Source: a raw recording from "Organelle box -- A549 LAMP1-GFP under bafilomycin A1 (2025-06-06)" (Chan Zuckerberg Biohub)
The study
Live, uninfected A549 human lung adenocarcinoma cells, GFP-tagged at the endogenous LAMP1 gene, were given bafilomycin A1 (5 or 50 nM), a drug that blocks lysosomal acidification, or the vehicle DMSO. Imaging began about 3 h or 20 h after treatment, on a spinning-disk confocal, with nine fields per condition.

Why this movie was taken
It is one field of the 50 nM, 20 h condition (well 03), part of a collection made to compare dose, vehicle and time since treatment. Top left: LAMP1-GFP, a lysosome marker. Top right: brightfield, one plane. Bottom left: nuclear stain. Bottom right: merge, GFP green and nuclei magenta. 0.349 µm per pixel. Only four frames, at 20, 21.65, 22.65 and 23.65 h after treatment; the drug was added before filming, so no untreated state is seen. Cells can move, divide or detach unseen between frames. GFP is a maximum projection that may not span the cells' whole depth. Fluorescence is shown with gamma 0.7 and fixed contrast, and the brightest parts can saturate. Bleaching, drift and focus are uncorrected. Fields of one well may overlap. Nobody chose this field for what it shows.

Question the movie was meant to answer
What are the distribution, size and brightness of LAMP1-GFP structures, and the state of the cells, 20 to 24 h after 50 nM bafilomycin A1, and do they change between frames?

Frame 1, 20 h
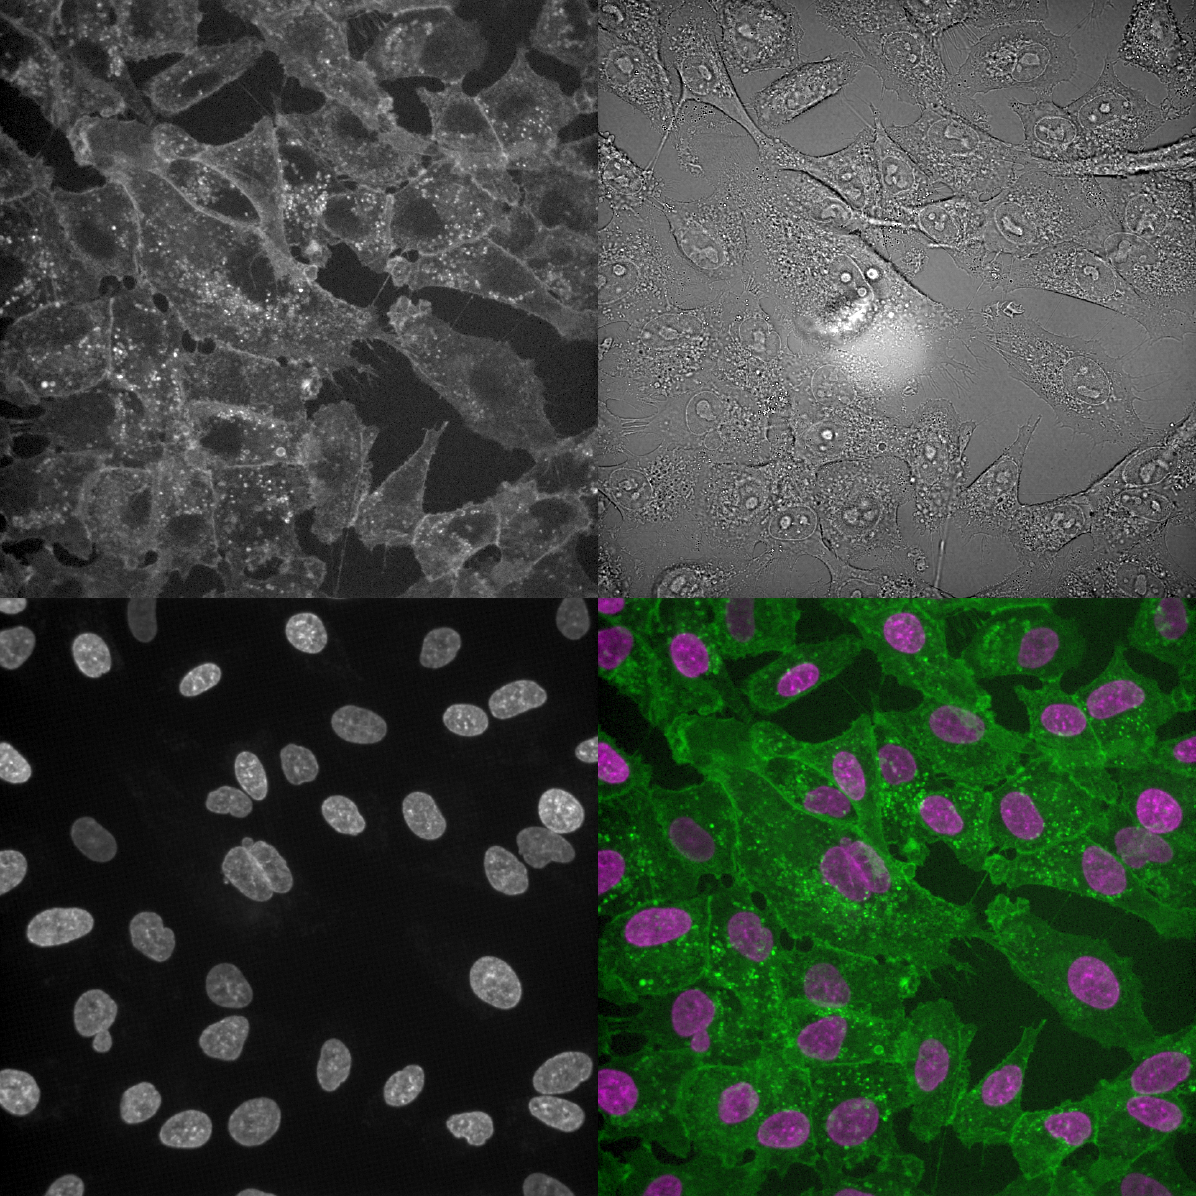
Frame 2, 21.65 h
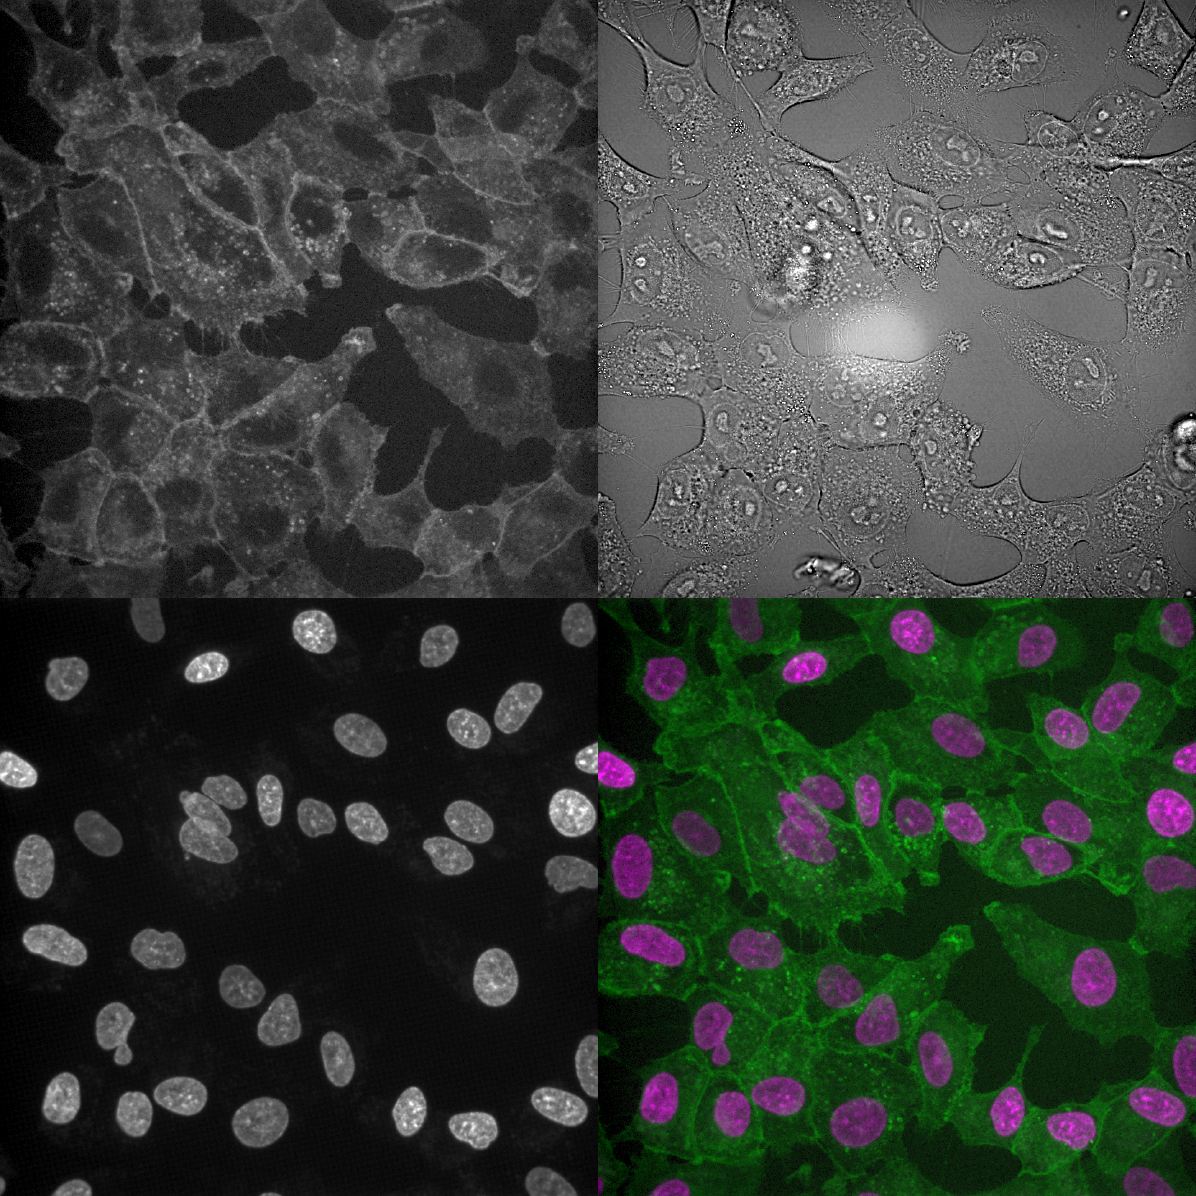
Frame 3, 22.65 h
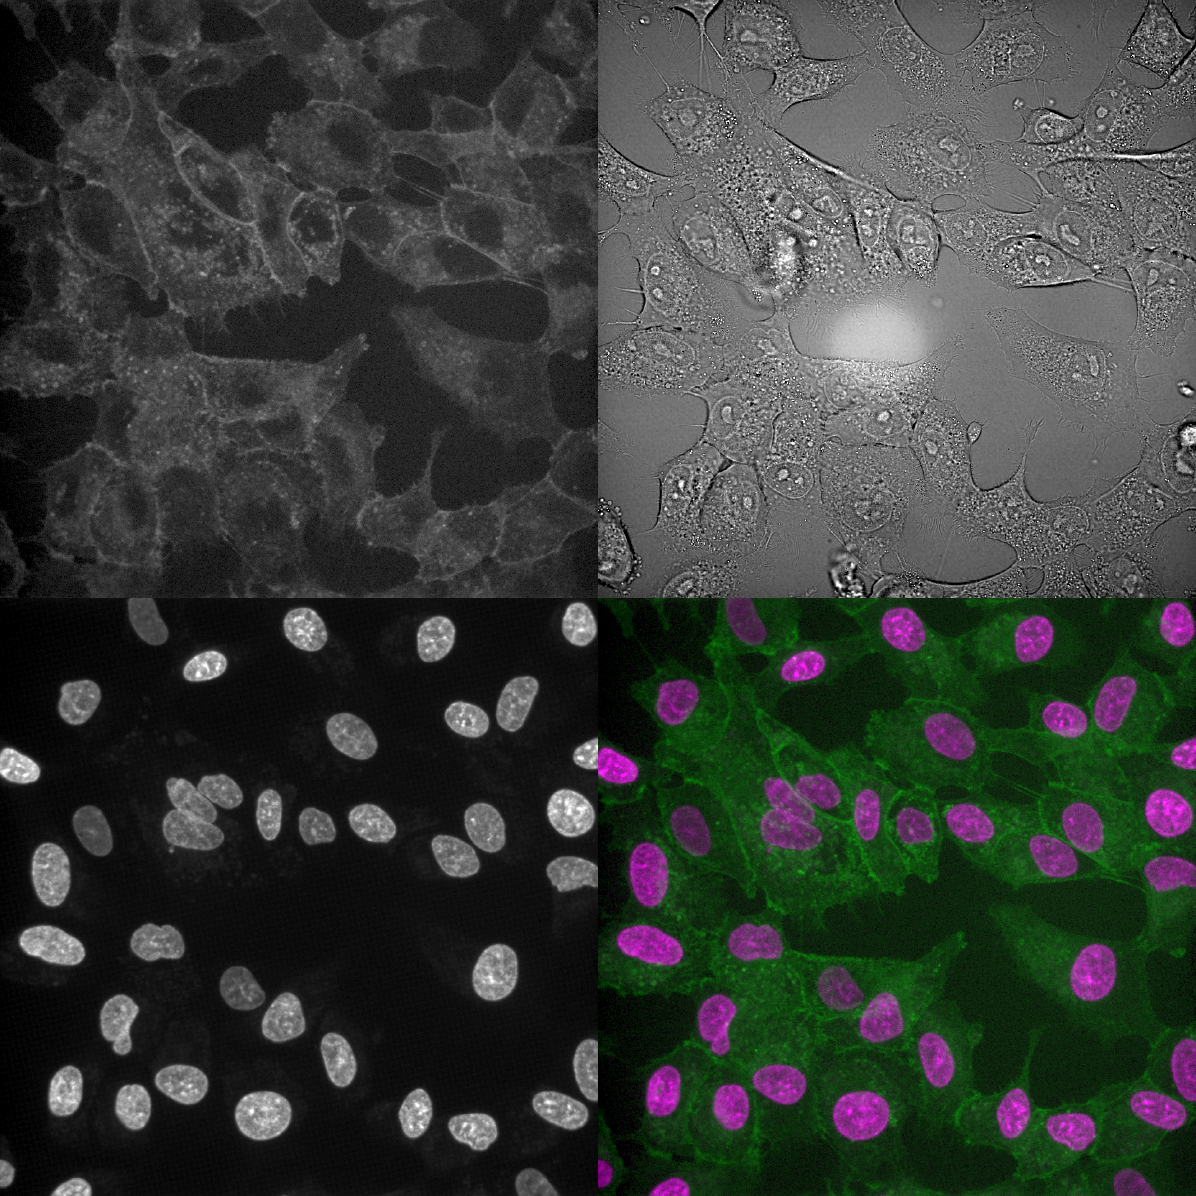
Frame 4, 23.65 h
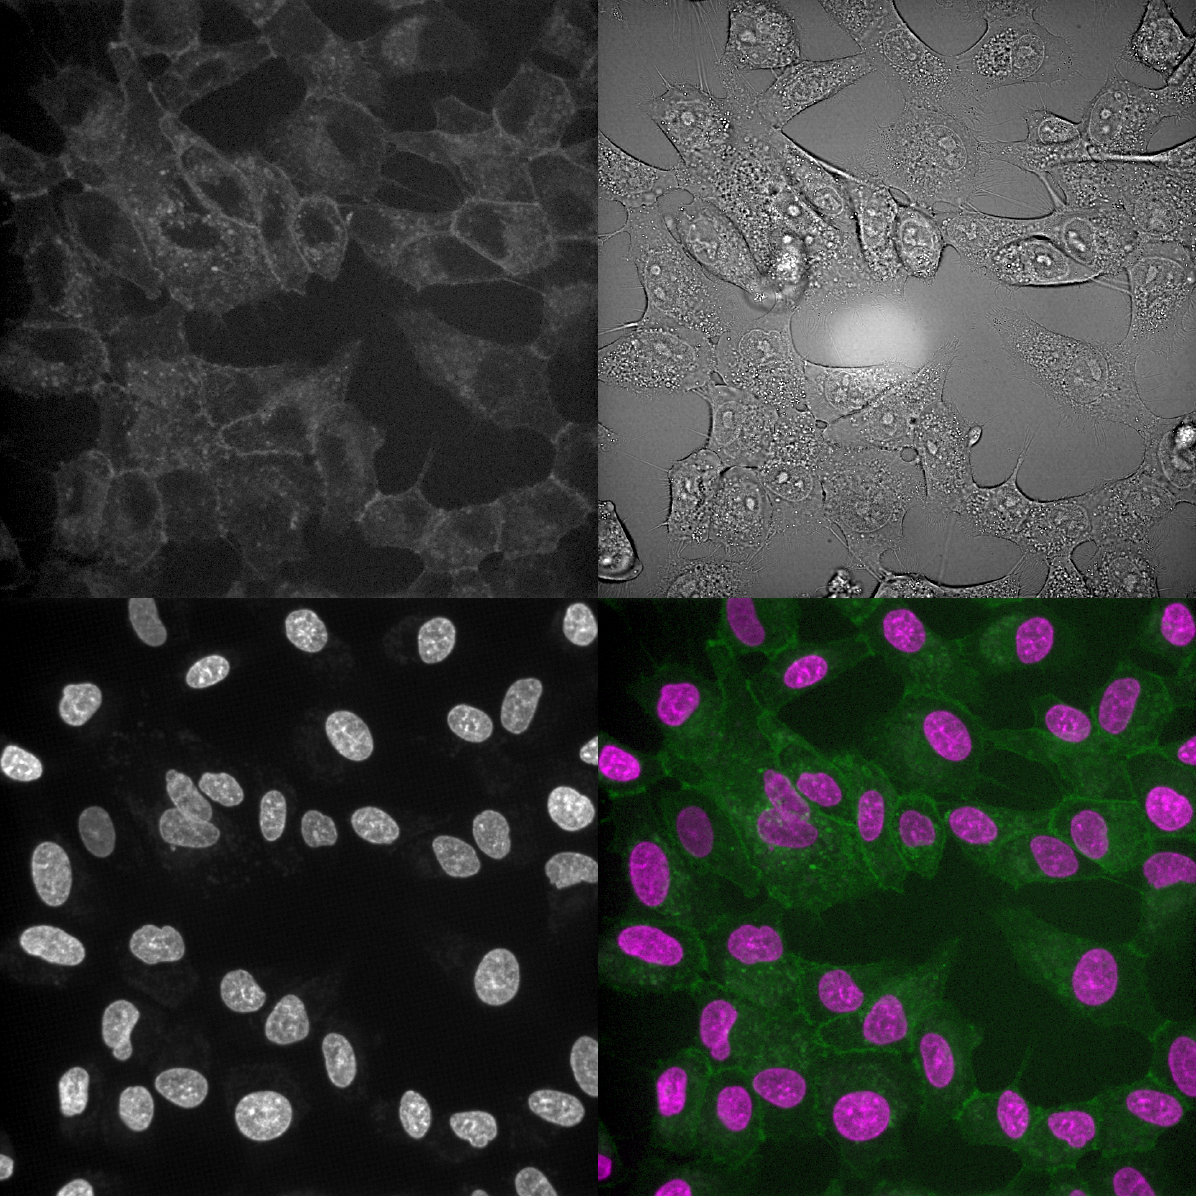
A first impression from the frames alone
Extranuclear specks and haze of nuclear stain build up in cytoplasm late in the V-ATPase block. Seen: faint granular nuclear-stain signal lies outside nuclei, barely detectable at 20 h and clearer from 21.65 h, widest around the giant cell and often on one side of the nucleus in others. It becomes clearer while LAMP1-GFP fades, which argues against simple GFP bleed-through. Established: with the V-ATPase blocked, trapping of a weak base by low pH should be weakened, so ordinary acid trapping of the dye is a poor explanation. Earlier comparison fields showed similar clouds at 20 h in 5 and 50 nM bafilomycin, but few in vehicle or at 3 h. Inference: the signal could be undigested DNA in stalled lysosomes or autophagosomes, mitochondrial DNA, dye bound to stored lipid, or autofluorescence. Continuing dye uptake could make a constant structure easier to see.

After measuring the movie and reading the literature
Nuclear dye specks appear outside nuclei after bafilomycin
In three filmed fields of lung cancer cells given a lysosome-blocking drug for 20 hours, many cells show faint grains outside the nucleus in the nuclear-dye channel, grains that are nearly absent from three vehicle or 3-hour fields; what the grains are, and whether the drug rather than a difference between wells causes them, is untested.

What cannot be tested comes first. There are no unstained cells, DNase treatment, DNA antibody, mitochondrial marker or replicate wells, and the dye is unnamed. Neither the identity of the signal nor its cause is shown.

What is seen is solid. Grains lie outside nuclei round the giant cell and beside many others. Clearly granular cells number 3/34, 16/36, 23/36 and 27/37 in frames 1-4, and 30/43 in the last frame of a second 50 nM field. Cell-free areas gave no specks, and injected specks were recovered 88-98% of the time.

The comparison is the strongest result. Nuclear staining brightens during filming in every opened movie, so controls were read at similar nuclear brightness: 0/22 granular cells in DMSO at 20 h, 0/25 at 50 nM and 3 h, 0/23 in DMSO at 3 h. The reader's refutation, equal specks in dye-matched vehicle, did not occur. But each condition is one well, and the 50 nM 20 h fields are more crowded; the sparse 5 nM field, granular in 9/17 cells, argues against crowding alone.

Build-up is weaker. Specks double from frame 1 to 2 with flat nuclear brightness and equal edge sharpness, but then only track or lag the dye (ratio 9.0, 11.6, 10.7, 9.75). At 5 nM they fall, from 9/17 to 4/22 cells. Dye loading, bleaching, local focus or redistribution may contribute.

Location is mixed. Specks lie where LAMP1-GFP is locally higher (z 6-16), yet at 50 nM pixel correlation is 0.05-0.13 and the brightest LAMP1 puncta have no consistent blue excess. That excludes bleed-through, and also leaves a lysosomal site unproved. Perinuclear clustering was not fully controlled. Acid trapping predicts most specks in vehicle, the opposite of what is seen.

Could processing have made it? The GFP maximum projection can create false overlap or miss true overlap; whether the nuclear channel is projected is not stated. Gamma 0.7 lifts dim signal and compression adds a grid, which was subtracted. These act on all movies alike, so they do not easily explain the contrast between conditions, but four frames cannot follow single grains.

Known biology makes several identities plausible: A549 cells store material under bafilomycin, and DNA accumulates in lysosomes lacking nuclease function. The nearest opened paper is PMC10209153; what remains new is the appearance in an ordinary nuclear-stain channel under this drug.

Commitment: drug- and time-dependent dye retention about 55%; autofluorescence about 20%; well or cell-state difference about 20%. Mainly undigested DNA in stalled lysosomes or autophagosomes: about 15%. Ten searches found no report of this exact appearance, a limited search. Practical value: nuclear-dye measurements in bafilomycin-treated cells may carry extranuclear signal.

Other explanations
1. Drug-induced autofluorescence, about 20%. For: absent at 3 h; lysosomal inhibitors raise lipofuscin-like fluorescence in RPE cells (PMC5412314, a check/585 nm, not blue). Against: specks double from frame 1 to 2. No unstained cells to decide.
2. Well, density, staining or phototoxic differences, about 20%. For: one well per condition; the 50 nM 20 h fields are denser (38-47 segmented nuclei against 21-28 in controls); the DMSO 20 h nuclei shrink by frame 4. Against: the sparse 5 nM field (19-22) has specks; DMSO frames 1-2, before collapse, do not.
3. Within the drug reading: lipid, RNA or dye aggregates (25%). For: A549 storage under bafilomycin. Against: no consistent signed brightfield contrast (z -1.0 to 1.8).
4. Within the drug reading: mitochondria or mtDNA (15%). For: many specks off GFP puncta. No marker to test it.
5. GFP bleed-through (<2%): blue at the brightest GFP puncta is 0.008±0.028 (n=344) in main frame 1, and in DMSO 3 h rises 0.055 to 0.52 while GFP falls.
6. Ordinary acid trapping (<2%): the undrugged wells have fewest specks.
7. Focus, compression grid, noise or projection (<2% for the drug/vehicle contrast): zero cell-free specks, stable edges. Local focus could still alter the time course.
8. Smooth haze, unlike grains, also appears in late vehicle frames and is probably nuclear glow or diffuse dye.

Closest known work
Nearest: PMC10209153 (opened, passages). Live PicoGreen shifts into Lysotracker-positive lysosomes when lysosomal nuclease PLD3 is lost in SH-SY5Y. Same: DNA-dye signal outside nuclei when lysosomal degradation fails. Differs: genetic defect, identified mtDNA. Left as new: grains in an ordinary nuclear-stain channel in live A549 at 5 and 50 nM bafilomycin for 20 h, identity unknown.
PMC7189491 (opened, passages): A549, 200 nM bafilomycin up to 24 h; LysoTracker lost, LAMP1 area up, storage inferred; DAPI only a counterstain in passages read.
PMC6413746 (opened, passages): extranuclear DNA with LC3/LAMP1 in old fibroblasts; bafilomycin 20 nM, 8 h, raises MX1/CXCL10; no drug-induced specks in passages read.
PMC12319223 (opened, passages): review, DNase II loss gives lysosomal DNA.
PMC8149644 (opened, passages): cytosolic mtDNA after lysosomal-gene depletion; no bafilomycin passage found.
PMC5412314 (opened, passages): inhibitor-raised autofluorescence, other cells and wavelengths.
PMC11468280 (opened, one passage): live Hoechst imaging; nothing on cytoplasmic specks in the passage returned.
PMC4614855 (abstract only): quinacrine in LAMP1-positive granules; uptake and retention inhibited, apparently by V-ATPase block (abstract truncated), the opposite direction.

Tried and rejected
Rejected: GFP bleed-through.
Against or null: brightest LAMP1 puncta show no consistent blue excess at 50 nM 20 h (main 0.008, 0.080, -0.174, 0.141; second field -0.026, -0.079, 0.031, -0.521). Shift search of +-8 px raised 50 nM r only from 0.07-0.17 to 0.09-0.19. Per-cell speck level against GFP granularity: rho -0.05 to 0.35 at 50 nM, inconsistent; against nuclear dye -0.21 to 0.57. Brightfield signed contrast none; absolute contrast raised only in some frames (z up to 3.4). Ring mean intensity does not separate drug from vehicle; granularity does. Specks fall at 5 nM. The few vehicle specks at 3 h also sit on bright GFP puncta, so some lysosomal blue signal needs no drug.
Failed: cell-free s.d. (infinite values at undefined border pixels of the grid estimate); interior speck counts were used instead.
Not run: distance-matched same-cell null for LAMP1 overlap.

